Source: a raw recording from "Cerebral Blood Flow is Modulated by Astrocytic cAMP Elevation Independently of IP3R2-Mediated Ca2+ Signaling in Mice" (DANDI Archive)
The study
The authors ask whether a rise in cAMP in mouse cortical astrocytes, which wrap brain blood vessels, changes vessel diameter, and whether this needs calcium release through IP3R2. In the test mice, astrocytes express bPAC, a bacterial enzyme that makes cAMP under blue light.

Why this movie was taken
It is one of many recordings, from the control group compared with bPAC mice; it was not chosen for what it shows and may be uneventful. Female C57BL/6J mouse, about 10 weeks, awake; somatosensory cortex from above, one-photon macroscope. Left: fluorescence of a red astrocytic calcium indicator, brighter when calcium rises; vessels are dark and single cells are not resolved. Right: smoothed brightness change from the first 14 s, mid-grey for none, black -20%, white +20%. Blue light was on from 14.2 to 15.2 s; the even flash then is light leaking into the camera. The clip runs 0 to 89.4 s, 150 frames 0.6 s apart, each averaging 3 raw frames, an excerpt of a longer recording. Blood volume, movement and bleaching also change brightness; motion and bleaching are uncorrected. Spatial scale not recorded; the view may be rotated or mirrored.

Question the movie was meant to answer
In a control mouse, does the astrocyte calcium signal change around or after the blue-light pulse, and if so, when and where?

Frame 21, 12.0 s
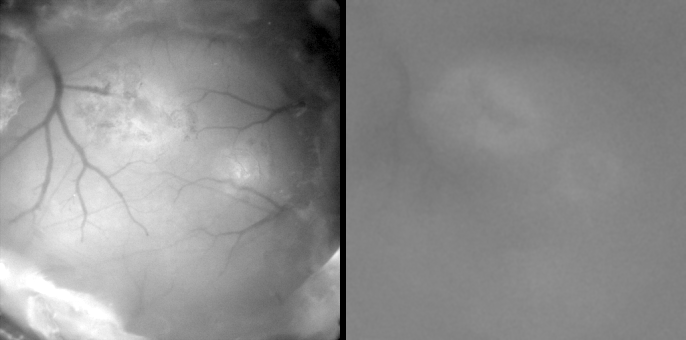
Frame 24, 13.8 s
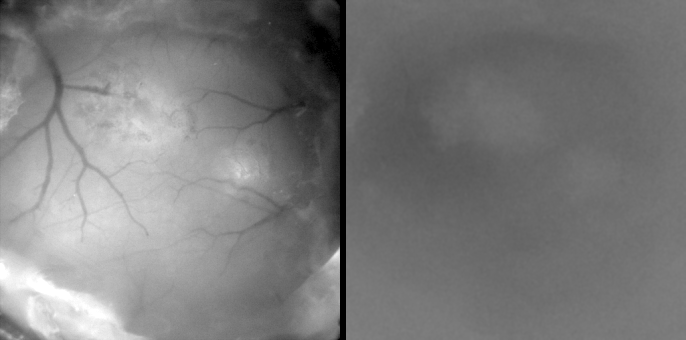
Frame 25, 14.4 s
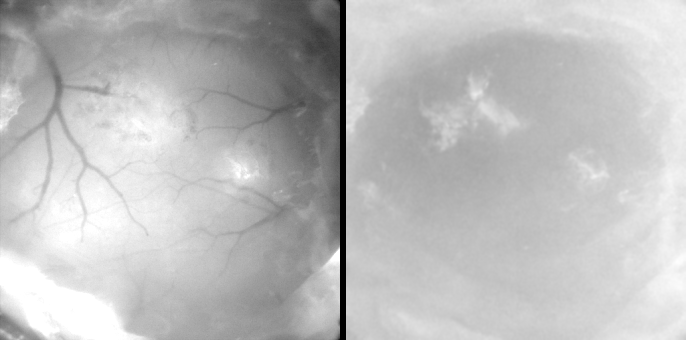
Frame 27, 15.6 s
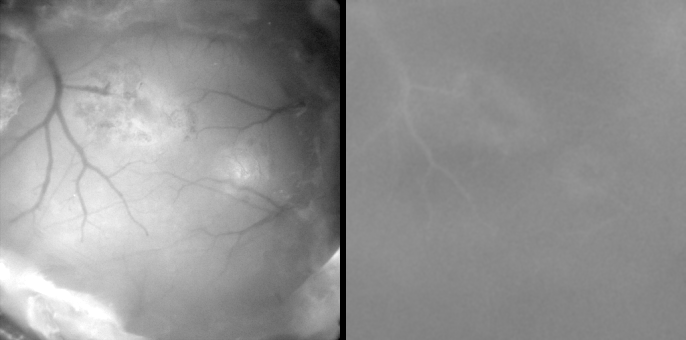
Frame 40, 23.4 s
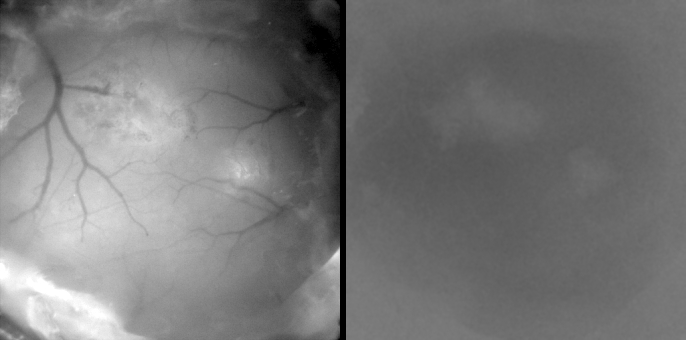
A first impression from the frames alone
Halo around the patches rises strongly but late and outlasts every large rise. Seen in frames: at 12.0-12.6, 20.4 and 84.0-84.6 s the tissue around the mottled cores stays bright after the rest of the cortex has fallen. At 84.6 s it is an isolated oval with a less bright core, and at 86.4 s core and halo merge into one relatively bright region. A similar ring surrounds the small bright patch at 17.4 s, so this may be a property of tissue around such patches. Established knowledge: astrocytes near injury become reactive and can change their calcium signalling, and heavy indicator expression can slow calcium decay by buffering. Inference: the halo could be reactive astrocytes around a small lesion, a zone of high indicator expression (for example an injection site, not stated in the background), or tissue whose blood volume rises less and so masks less of the calcium signal. The third option would make the halo the cleanest calcium readout and the fast fall elsewhere mostly haemodynamic.

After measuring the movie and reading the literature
Blemished brain patch brightens and fades slightly late
In one control mouse, tissue in and around two blemished patches of cortex brightens and dims a fraction of a second later than the tissue around them, in every rise measured in two recordings; whether blood, optics, indicator level or real calcium causes this is untested.

What cannot be tested comes first: no haemoglobin channel, calcium-insensitive reporter or histology exists here, so the cause of the effect is open. The timing difference is seen; its mechanism is not.

The cortex of this awake control mouse brightens almost everywhere in waves of a few seconds, before and long after the blue pulse. The first reader saw an oval around mottled cores that stays bright when the rest dims. The oval is real. Tissue beside the core is later than four surrounding sectors in 6 of 6 timed rises here and in 6 of 6 in this mouse's second awake recording, sometimes by almost nothing. In the three large rises half-fall is 0.24-0.57 s later and half-rise 0.05-0.35 s later.

The description needs narrowing. The core is not silent: it rises 12-16% and is late too. The late region is a filled patch that looks like a ring because the core changes less. It is no stronger than cortex to the west, and it is not the last to fade: the small patch falls later, and an unblemished region lags as much.

Could processing have made it? The clip averages three raw frames into 0.6 s steps, so sub-frame times are interpolated, but all pixels share that sampling. The unsmoothed left panel gives the same result, and motion is at most 0.08 px by a method that recovered imposed shifts. The excerpt contains only part of the recording, so later rises are unseen. The reference period includes a large rise, which exaggerates the isolated oval and brightens weakly changing cores at rest.

Blemishes detected blindly by low amplitude were late at 3 of 3 spots in this movie, the same 3 in the second, and 1 of 1 in another mouse, but 0 of 1 in the bPAC mouse; one mouse was untestable by this rule. The anaesthetised movie tests nothing.

Blood is the leading suspect: vessels lead their flanks in 5 of 5 awake movies, and calcium-insensitive GFP is known to show large blood-driven changes. Yet vessel contrast removed only part of the delay here and none in two other mice, and it is nearly the derivative of the global signal in this movie. High indicator expression fits a low-pass and known buffering, but bright cortex just south is not late. Reactive astrocytes have only location in their favour.

The source paper was not found in open text; only its record was read. I judge this a small, reproducible local delay in a mixed signal: a useful caution, of low biological interest until a control reporter is imaged.

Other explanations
(1) High indicator expression, perhaps an injection site, slowing the signal by buffering: about 30%. For: ring baseline exceeds cortex to the east (display value 199 near the core, 129 at 55-75 px) and lag correlates with brightness in the main movie (r=0.59); a low-pass of the surround leaves less residual than scaling, vessel proxy or pure delay (0.654 vs 1.581, 0.931, 0.981 against west); buffering lowers amplitude and slows transients. Against: against the far-south region the low-pass barely beats a pure delay (0.441 vs 0.450); south of the patch brightness stays about 208 while lag falls from +0.17 to -0.10 s; brightness also follows illumination and skull thickness; no injection site is recorded. (2) True regional or depth difference in astrocyte calcium timing in healthy tissue: about 18%. For: smooth lag gradients in every awake movie, equal rise and fall lag in the main movie. Against: 7 of 8 blind-detected testable blemish measurements (4 distinct of 5) are late. (3) Reactive astrocytes around a lesion: about 8%. For: location only. Against: the core is late as well, the delay is sub-second, no histology. (4) Motion, display, smoothing or averaging artefact: about 4%; see tests in a check.

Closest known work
Nearest opened: PMC12119086, haemodynamic occlusion gives large, spatially heterogeneous changes in widefield and two-photon fluorescence even with calcium-insensitive GFP. Same: uncorrected fluorescence in awake mouse cortex with a blood component. Differs: neurons, green label. What is left as new is only the reproducible sub-second delay centred on blemishes in a red astrocyte signal. PMC11550887 (opened, passages): added buffers lower amplitude and slow calcium transients; not widefield or astrocyte patches. PMC11265795 (opened, passages): confined aberrant calcium waves after viral indicator expression; hippocampal neurons, reported not in neocortex. PMC6712371 and PMC3665593 (not opened, openings only): calcium signals near ischaemia or microhaemorrhage; the openings do not show a persistent delayed halo.

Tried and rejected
Motion: validated with imposed shifts, at most 0.08 px found. Smoothing of the right panel: rejected, unsmoothed left panel gives the same order in 12 of 12 rises. Chance placement: blind blemish test. Saturation: 0.5% of ring pixels. Silent core: rejected. Vessel-contrast correction: inconclusive. Brightness as sole cause: rejected by the southern sector. Bleaching: the anaesthetised movie shows no halo-shaped bleaching. Literature on reactive astrocytes: no match in the returns.

